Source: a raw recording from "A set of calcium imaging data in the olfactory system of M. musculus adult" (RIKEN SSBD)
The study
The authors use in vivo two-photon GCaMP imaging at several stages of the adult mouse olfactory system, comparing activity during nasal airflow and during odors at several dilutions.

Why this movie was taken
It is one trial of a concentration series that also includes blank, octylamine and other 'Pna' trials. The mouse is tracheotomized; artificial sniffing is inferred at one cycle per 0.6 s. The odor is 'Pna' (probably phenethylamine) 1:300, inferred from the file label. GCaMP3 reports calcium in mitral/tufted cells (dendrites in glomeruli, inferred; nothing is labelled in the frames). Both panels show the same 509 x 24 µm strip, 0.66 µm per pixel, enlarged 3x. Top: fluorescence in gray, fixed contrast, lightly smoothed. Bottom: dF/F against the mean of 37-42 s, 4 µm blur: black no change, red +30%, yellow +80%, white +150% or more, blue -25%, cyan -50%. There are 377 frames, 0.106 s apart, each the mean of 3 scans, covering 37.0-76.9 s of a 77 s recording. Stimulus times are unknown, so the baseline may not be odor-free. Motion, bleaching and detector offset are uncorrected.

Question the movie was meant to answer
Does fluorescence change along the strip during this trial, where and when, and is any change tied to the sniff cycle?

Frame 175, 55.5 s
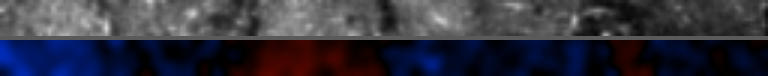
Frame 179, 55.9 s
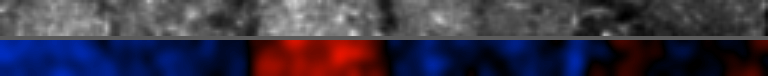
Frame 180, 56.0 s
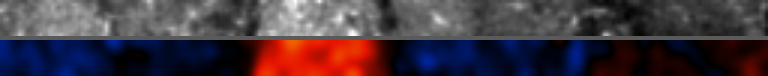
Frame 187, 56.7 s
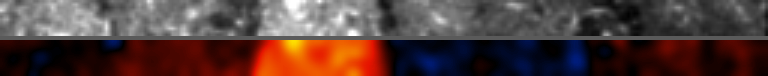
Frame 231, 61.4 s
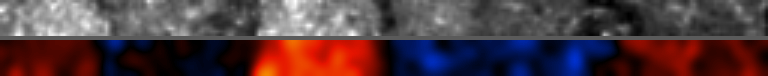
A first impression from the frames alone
Odor removes the airflow rhythm from one territory and holds it near its no-airflow floor. Seen: these tufts fall to about 5-9% below baseline at 55.5 s. Their swing shrinks from about 6% to 1%, and they recover within one sniff at 62.1 s. After airflow stops near 70 s they settle at almost the same level, about 10% low. The bright-end glomerulus keeps a 9% swing throughout, so the sniff itself continues. Per the notes, the blank dips but keeps about three quarters of the swing, and more swing is lost at higher concentration. Inference: the odor cancels airflow-driven excitation here, more than it adds a deeper inhibition. Candidates are lateral or presynaptic inhibition, or odor antagonising these glomeruli's own receptors. In the first frames the deficit begins before the large central burst, so that burst cannot have started it.

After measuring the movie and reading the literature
Odor nearly stops the airflow rhythm in neighboring glomeruli
In one mouse, all four odor trials checked weakened or abolished the airflow-driven rhythm in two patches of olfactory bulb output cells and lowered their signal towards its no-airflow level, while the one odor-free trial mostly kept the rhythm; the cause is untested.

What cannot be tested comes first. These movies have no image of the receptor axons, no drug, no nasal-flow trace, one blank and one trial per condition in one mouse, so the mechanism stays inferred.

What is seen is clear. Without odor, mitral/tufted dendrites brighten and dim with each 0.6 s artificial sniff. During 1:300 the central glomerulus brightens, while the two patches beyond the second dark gap drop from about 10-11% swing to 2.5% and sink about three quarters of the way to their no-airflow level, then recover. Over all odor trials, 24 of 24 three-sniff windows in these patches fall below every pre-odor window of the same trial. In the blank 3 of 6 do, and only slightly. Swing kept is 0.83 in the blank, then 0.5, 0.24 and 0.10 with rising concentration; concentration is confounded with trial order.

Could the processing have made it? The movie averages three scans and smooths; both are the same before and during odor, and the rhythm survives them. The excerpt starts at 37 s, so the baseline choice shifts percentages but not the absolute swing, which falls too. The unknown offset inflates percentages, not swing ratios. Movement is at most 0.1 pixel and stray light would hide a dip.

What it means is less certain. The first reader proposed that odor cancels airflow-driven excitation. Within odor trials mean and rhythm do fall together, but in the blank the mean falls without an equal loss of rhythm, so valve-related flow changes contribute. Calcium also has a floor, so lost drive and strong inhibition look alike. The claim that the deficit precedes the central burst fails: the order changes with threshold and the onset test gives 13 false onsets in 45 windows. Octylamine shows that the central glomerulus is not needed: it stays flat while both patches go silent, and they stay silent in 6 of 6 later windows. The dark-end glomerulus stays active over that time, which suits lasting inhibition; slow clearance from receptors would look the same. Against a visible neighbor as the source, neither neighbor's mean response grows with Pna concentration while suppression does. In octylamine the bright end also halves its swing.

The nearest paper opened, PMC11908152, already describes concentration-dependent suppression of some mitral/tufted glomeruli beside excited ones. What remains is the within-trial comparison with airflow rhythm and no-airflow level, and the unread source, probably Iwata and colleagues 2017, may contain it. I call it a new case of a known kind: odor-evoked suppression 90% likely, circuit inhibition as main cause 55%, receptor-level suppression 25%.

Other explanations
1) Suppression at the receptor neurons (inverse agonism, antagonism, or block of airflow responses): 0.25. For: dose-graded, near-complete loss; in octylamine 6 of 6 post-odor windows of D/E stay within the air-off noise (0.8-2.4%; noise maximum 2.0-2.6%) while A swings 8.9-12.4%, as a slow-clearing ligand would give. Against: sustained G activity explains persistence too; after all 3 Pna trials the rhythm returns quickly.
2) Valve-related flow change: 0.05-0.1 as main cause, a proven contributor. For: the blank D/E mean drops 34-40% of the way to floor, with D deviating at 55.44 s and A at 55.34 s; A's swing also falls to 0.76 in the blank and 0.53 in octylamine. Against: blank D/E keep 82-84%; A keeps 84-96% in Pna. In octylamine alone a reduced flow cannot be excluded as a part cause.
3) Order or state drift: 0.05. File numbers imply blank 1, octylamine 3, 1:100 7, 1:300 8, 1:8100 11, so dose runs with order. Against: each trial has its own pre-odor control.
4) Motion, focus, bleaching, scattered light: 0.02. Shift at most 0.1 px; structure correlation falls to 0.947 at 1:300, 0.863 at 1:100, 0.816 in octylamine, as a changed contrast of bright features also would. Light from C does reach the near gap (r 0.34-0.52) but not the D edge (r -0.14 to 0.05), and it would brighten D, not darken it.

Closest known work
NEAREST OPENED: PMC11908152 (passages read). Same: some M/T glomeruli are suppressed, more so at higher odor concentration, and suppression covaries with excitation of others (18 of 27 preparation-odor pairs). Left as possibly new: comparison of the loss with both the airflow rhythm and a no-airflow level in the same trial; the passages read do not make it.
PMC6597857 (opened): GCaMP with artificial inhalation at 0.25 Hz; reports odor-evoked suppression as rare there, and cites earlier work in which about a third of MTCs show it. Differs in rate and in cells.
PMC7335155 (opened): odor antagonism in sensory neurons, axons and somata; mixtures, not odor against airflow.
PMC7378796 (opened): sniff-locking of input and output and odor phase shifts; not this loss in the passages read.
PMC12506969 (opened), PMC13116878 (opened): airflow-driven bulb activity.
Iwata 2017: not opened, and may contain this.

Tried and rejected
Onset order as evidence for or against a lateral cause in Pna: withdrawn; threshold-dependent, false onsets in 13 of 45 windows. C as a necessary neighbor: rejected, octylamine suppresses D/E with C at -6%. Strict proportional loss of mean and swing: holds in odor trials but fails in the blank (34-40% of mean drop, 16-18% of swing). Airflow stop: rejected in Pna, A continues. Light leak, motion: rejected as causes. 'A keeps its swing throughout': true at 1:300 overall (0.87), but 1 of 3 windows falls below its pre minimum (13.6 vs 15.3), and 3 of 3 in octylamine.

